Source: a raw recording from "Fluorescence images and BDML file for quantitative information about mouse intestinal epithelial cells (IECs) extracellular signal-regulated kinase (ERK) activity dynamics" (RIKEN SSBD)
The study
ERK activity was imaged in mouse small-intestinal epithelium, in a living mouse and in organoids, with the nuclear FRET sensor EKAREV-NLS, whose FRET/CFP ratio rises when ERK phosphorylates it. Organoid experiments have a 5-frame baseline and a 30-frame run after TPA, EGF or a kinase inhibitor; many baselines here lack their treatment run.

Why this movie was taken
It is the baseline before an EGFR inhibitor; no drug is added during it. The organoid, in Matrigel, had CHIR99021 (Wnt activator) for 24 h, then EGF/Noggin/R-spondin medium alone for 24 h. Two-photon imaging, 840 nm. Left, grey: sensor brightness (CFP+FRET), showing nuclei. Right: FRET/CFP ratio, blue (0.81, lower ERK activity) through cyan, green and yellow to red (1.46, higher), dimmed by brightness; the range is specific to this movie. Top: maximum projection of 21 planes 4 µm apart (ratio from the brightest plane); bottom: plane 6 alone. 5 frames, 60 s apart, 0 to 4.0 min; 0.497 µm/pixel. Background subtracted, lightly smoothed, drift not corrected. Channel order is inferred. Colour outside nuclei (debris, autofluorescence) does not report ERK. No clock or scale bar is printed.

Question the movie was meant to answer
Before any inhibitor, what is the ERK activity of individual nuclei in an organoid after CHIR99021 washout, and does it vary between cells or over minutes?

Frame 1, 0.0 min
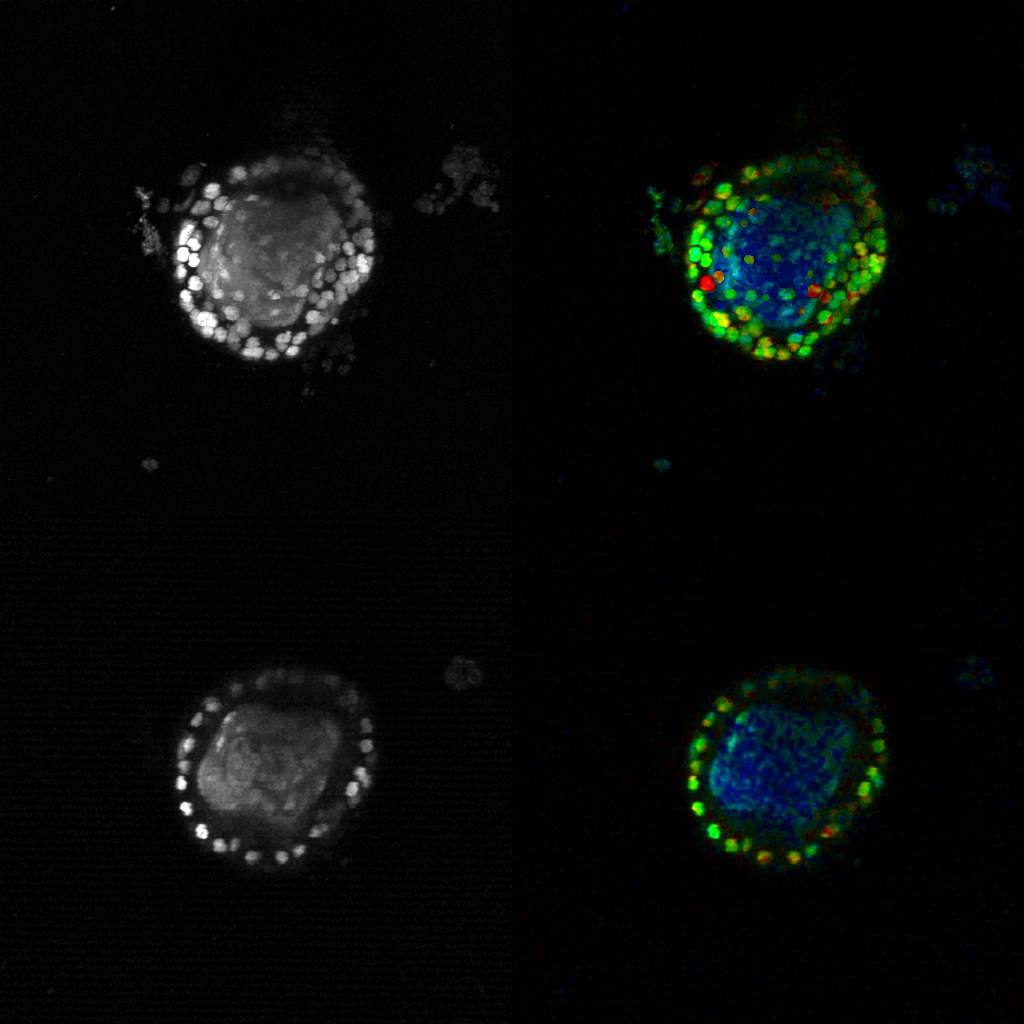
This mouse small-intestinal organoid is a closed epithelial cyst. In the single plane its nuclei form a one-cell-thick ring, set toward the outer, basal side facing the Matrigel, around a lumen packed with material that is probably shed, dying cells. No crypt-like buds are obvious, so the organoid is still roundish a day after CHIR99021 was removed. From other work, CHIR mimics Wnt by blocking GSK3 and favours stem and progenitor cells, and its removal lets differentiation resume; cell types cannot be told apart here.

EGF in the medium, along with ligands the cells may make themselves, can activate EGFR and, through Ras, Raf and MEK, ERK. Active ERK phosphorylates EKAREV-NLS in the nucleus and raises its FRET/CFP ratio. The later EGFR inhibitor would test how much of this activity depends on the receptor; these five frames set the reference.

At the start, most clearly labelled nuclei report middle to upper-middle ERK activity for this range, but neighbours differ: a few reach the top beside much more moderate cells. One time point cannot separate lasting differences from brief pulses caught at different phases. The lumen's low ratio is not an ERK readout, and ratios in the dim nuclei are less reliable.

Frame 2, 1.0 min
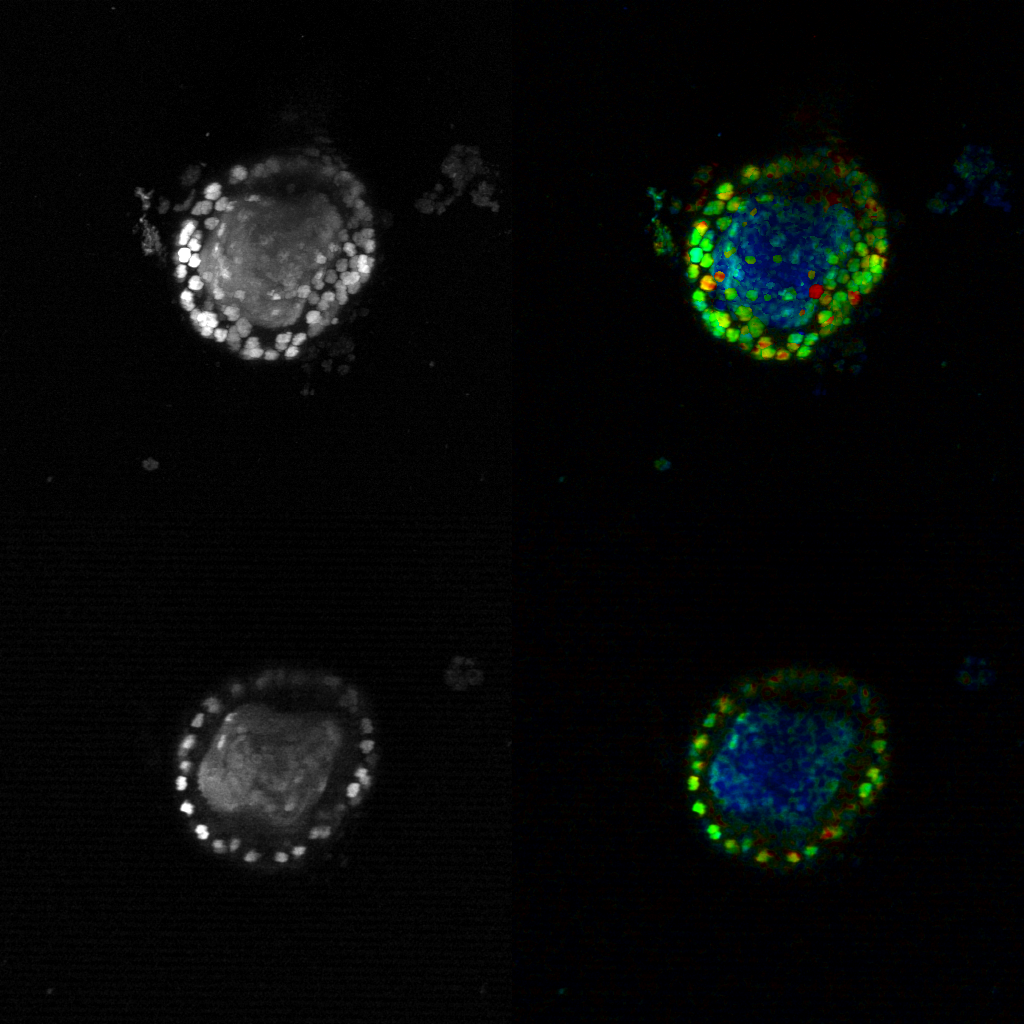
Individual cells appear to be adjusting ERK activity separately while the organoid's overall level holds. The nucleus at the top of the range on one flank drops to a more moderate ratio, although its neighbour stays high. Across the organoid, an already high nucleus rises to the top of the range, and another at the outer edge also climbs. On the first flank, one nucleus gains a high-ratio part while another nearby falls slightly. Most other nuclei, including most of the single-plane ring, keep roughly their earlier levels.

Changes in opposite directions argue against a shared cause such as bleaching or a medium-wide shift in EGF. A likely explanation is local EGFR-ligand input, or feedback and phosphatases ending a pulse; the sensor reports the balance of ERK phosphorylation and dephosphorylation, which can shift within minutes. One interval cannot establish pulses, and small changes may be noise or a change in which plane supplies the projected ratio. No wave spreads between neighbours here.

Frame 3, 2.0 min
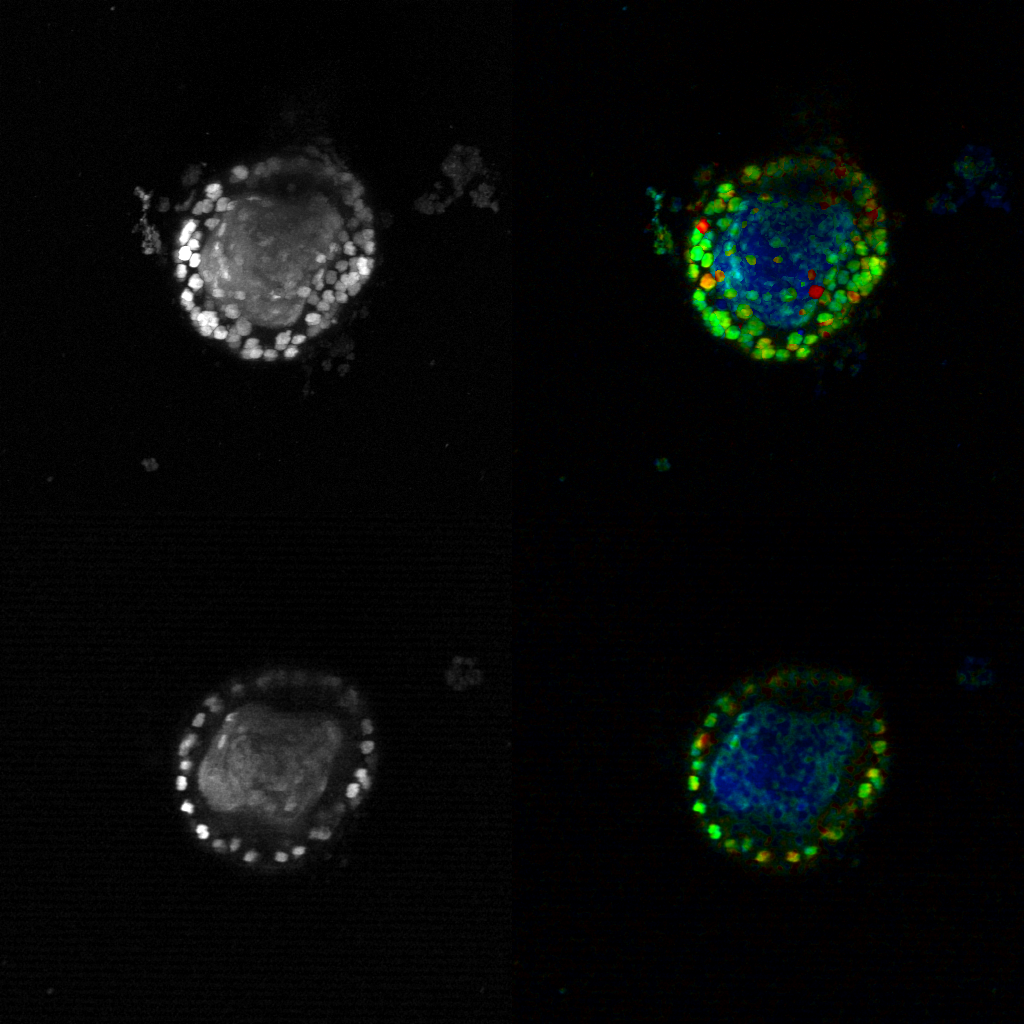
One cell on the flank now appears to raise its ERK activity sharply. The nucleus with only a high-ratio part a minute ago reads near the top of the range across its area, about 1.43 against 1.18 at the start, a change several times the usual frame-to-frame scatter. The single plane also shows a local rise there, so a pure projection effect is less likely; the high signal is dim in that plane and lies on the lumen side of a moderate nucleus, so a nucleus shifting position could contribute. Its immediate neighbours remain moderate, so the activation has not visibly spread.

Other cells move the opposite way. A nucleus at the base that rose over the previous minute drops steeply, from about 1.36 to 1.15, without dimming. The nucleus next to the very high one beside the lumen continues a fall from about 1.40 at the start to 1.20. A short rise and fall like that at the base would fit a pulse ended by feedback or phosphatases, but two intervals cannot prove it. Rises and falls are about balanced across the organoid, so its overall level holds.

The very high nucleus beside the lumen stays high while its neighbour falls, hinting that sustained and changing ERK states coexist side by side.

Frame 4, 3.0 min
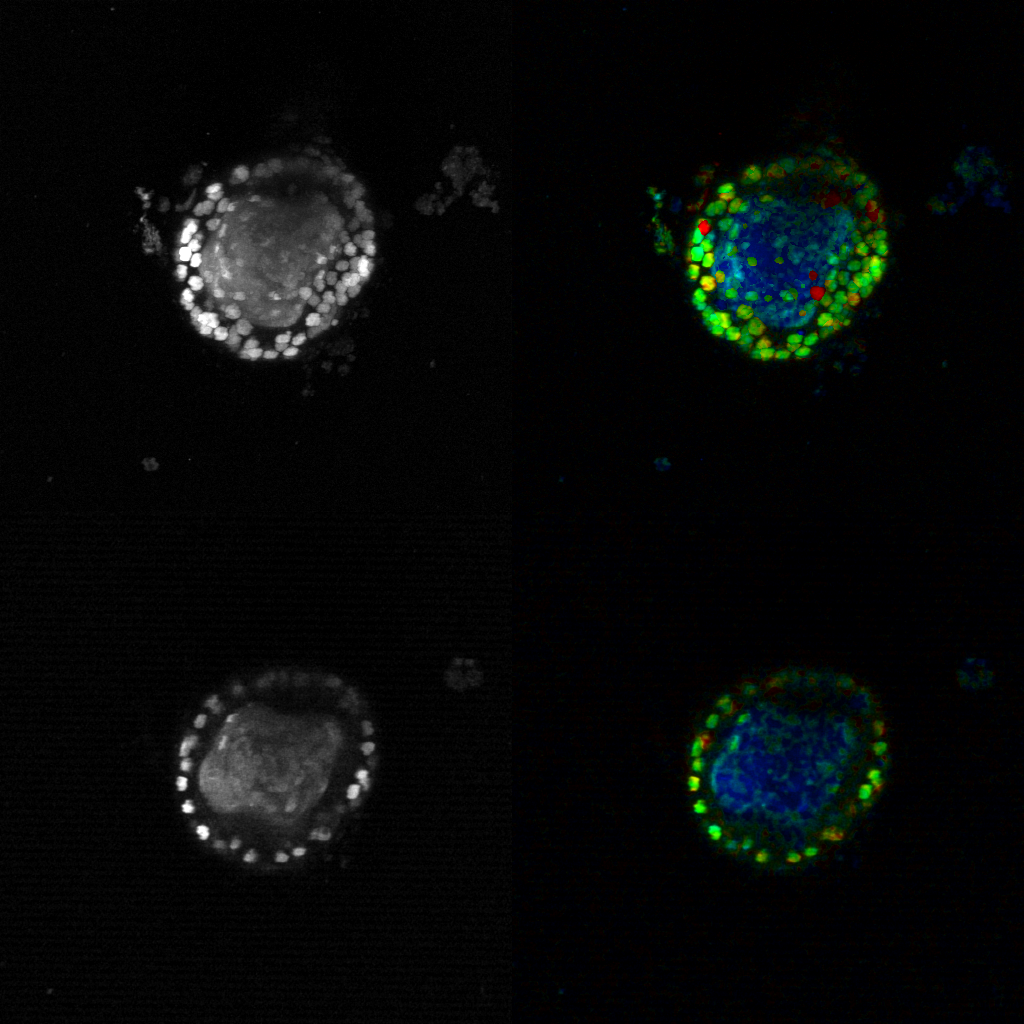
The strongly activated cell on the flank holds its ERK activity for at least another minute. Its nucleus stays at the top of the range while its neighbours remain moderate, so the rise was not a single-frame flicker and has still not spread. In the single plane its high signal remains beside a moderate nucleus, on the lumen side. Intestinal nuclei are known to move toward the lumen as a cell enters mitosis (PMC5702049), so entry into division is one possible guess for this cell, though nothing here marks cell-cycle stage.

Lower on the same flank, two adjacent nuclei ease down together by about 0.06, though they stay in the upper part of the range. Dephosphorylation of ERK and of the sensor is probably outpacing new phosphorylation there. Their shared decline could reflect fading local ligand input, but steps this small are close to the measurement scatter and may coincide by chance.

The very high nucleus beside the lumen is unchanged. A smaller, dim signal next to it climbs again, but it is too faint to count as strong evidence for another active cell. In the single plane, some basal nuclei ease down while one at the lower flank appears to rise in part. Most others hold, and the organoid's overall level is steady across this interval.

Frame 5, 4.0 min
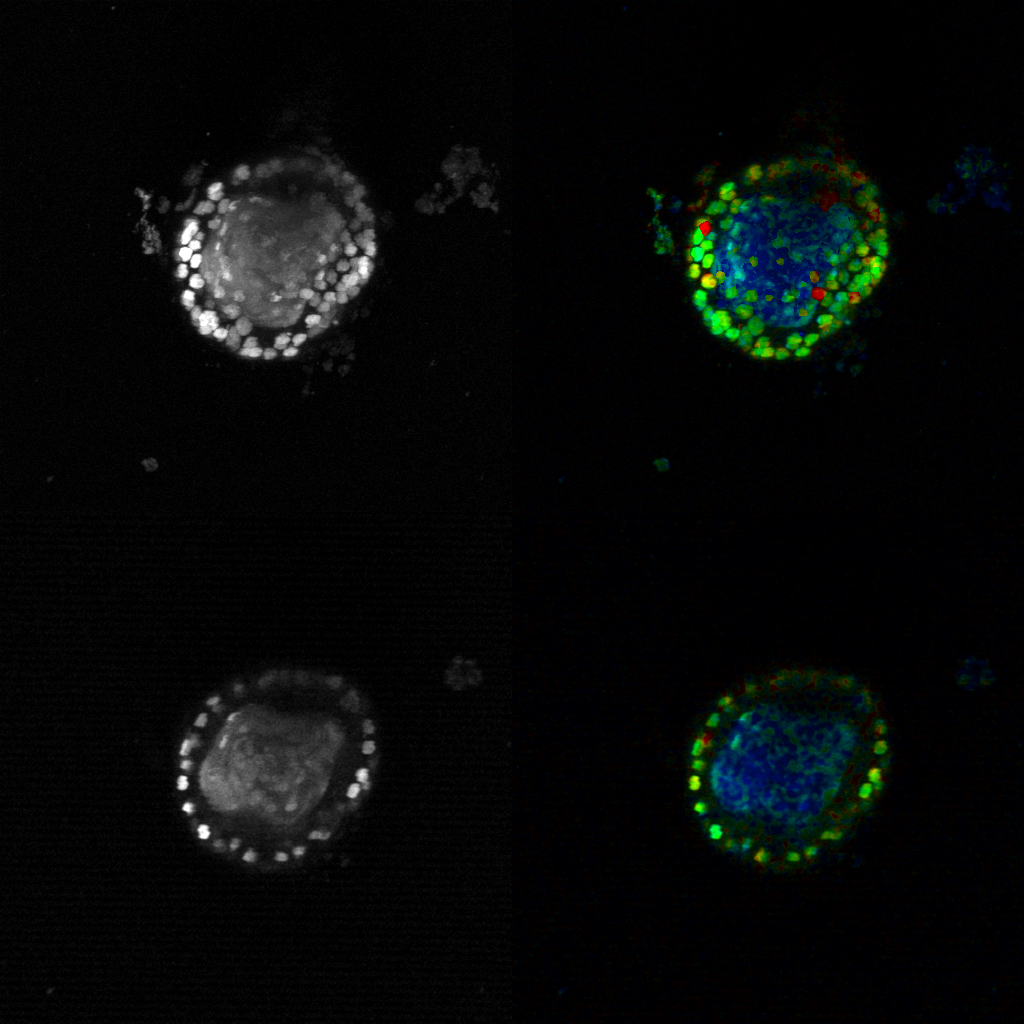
The organoid ends its baseline with ERK activity broadly maintained and still uneven from cell to cell. The typical nucleus is only a few percent of the range lower than at the start, and nuclei that began relatively high or low mostly still are. The strongly activated flank cell stays near the top of the range for a third frame, with high ratios also persisting there in the single plane, while adjacent nuclei remain moderate. Its high state has therefore outlasted a minute-scale flicker, without visible spread to neighbours.

The very high nucleus beside the lumen also holds, while the nucleus next to it, high at the start, stays moderate. The smaller, dim signal near them falls back and the lower-flank nucleus that rose in part in the single plane eases down, so both brief rises may be noise. Two nuclei near the base also dip, while one on the outer flank gains a higher-ratio part, though its average hardly changes.

Cells probably differ in ligand input, EGFR-pathway sensitivity or phosphatase feedback. Four minutes cannot show how long high states last: in cultured mammary epithelial cells, ERK bursts at low EGF last 20-30 minutes (PMC6387119). Without the inhibitor run, their EGFR dependence remains untested.

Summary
This intestinal organoid is a closed, roundish epithelium one cell thick around a packed lumen. EGF in the medium, and probably ligands from the cells, can drive EGFR, Ras, Raf, MEK and ERK, while phosphatases and feedback oppose them. EKAREV-NLS reports that balance in each nucleus. At 0 min most well-labelled nuclei have middle to upper-middle ratios (about 1.1 to 1.25), with a few much higher beside moderate neighbours. By 1 min one flank nucleus has left the top of the range; it eases further by 3–4 min, as does its smaller neighbour, both ending above or near the typical level. Higher on that flank, another cell begins to rise at 1 min, nears the top by 2 min and stays there through 4 min without visible spread. A nucleus seen beside the lumen is already high at 0 min and at the top from 1 to 4 min, while the one next to it falls from about 1.40 to 1.20 by 2 min and stays moderate. Some base nuclei decline, one after a brief rise at 1 min, yet most of the organoid keeps its level. No wave or collapse appears.

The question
The movie answers partly. Before inhibitor, most clear nuclei read in the middle to upper-middle of this movie's range, and a few reach its top. Cell-to-cell variation is clear in every frame, and most nuclei keep their relative level over four minutes. Variation over minutes is best supported by the flank cell that rises from about 1.18 to 1.43 between 0 and 2 min and stays high, with a matching local rise in the single plane, and by the falls lower on that flank and next to the very high nucleus. Frame-to-frame scatter is about 0.05, so many smaller changes may be noise or plane switching. ERK bursts in cultured mammary cells can last 20–30 min (PMC6387119), so five frames cannot separate pulses from slow drift. Untreated baseline organoids in the same dataset also show mixed high and low nuclei and individual cells that change within minutes, so neither feature is peculiar to CHIR washout. Their different size, labelling and depth prevent a comparison of levels, and without the inhibitor run EGFR dependence cannot be judged.

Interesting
1. One flank cell switches to high ERK activity within about two minutes, and its neighbours do not follow by 4 min. This could mean cell-intrinsic activation or very local ligand input. In the single plane its high signal comes to lie on the lumen side of a neighbouring nucleus; since nuclei move that way before division (PMC5702049), entry into mitosis is a further guess. I am fairly sure of the rise, less sure that no nuclear movement contributes, and unsure of the cause. Longer imaging with EGFR or ADAM17 inhibition and a cell-cycle marker would test it.

2. The nucleus beside the lumen stays very high for minutes while the one next to it falls, so a shared local ligand cannot easily explain both. It could be a distinct cell type, a dividing cell, or a stressed or extruding cell. I am moderately sure it persists; it is fairly dim, and projection may misplace it. Depth-resolved tracking, then lineage and cleaved-caspase staining, would help.

3. Several base nuclei start high and are lower by 3–4 min, suggesting a fading local patch of signalling. Confidence is low, because some also dim in the single plane and focus drift or noise could contribute. Tracking nuclei in three dimensions and testing whether neighbours' ratios correlate more than distant cells' would decide.

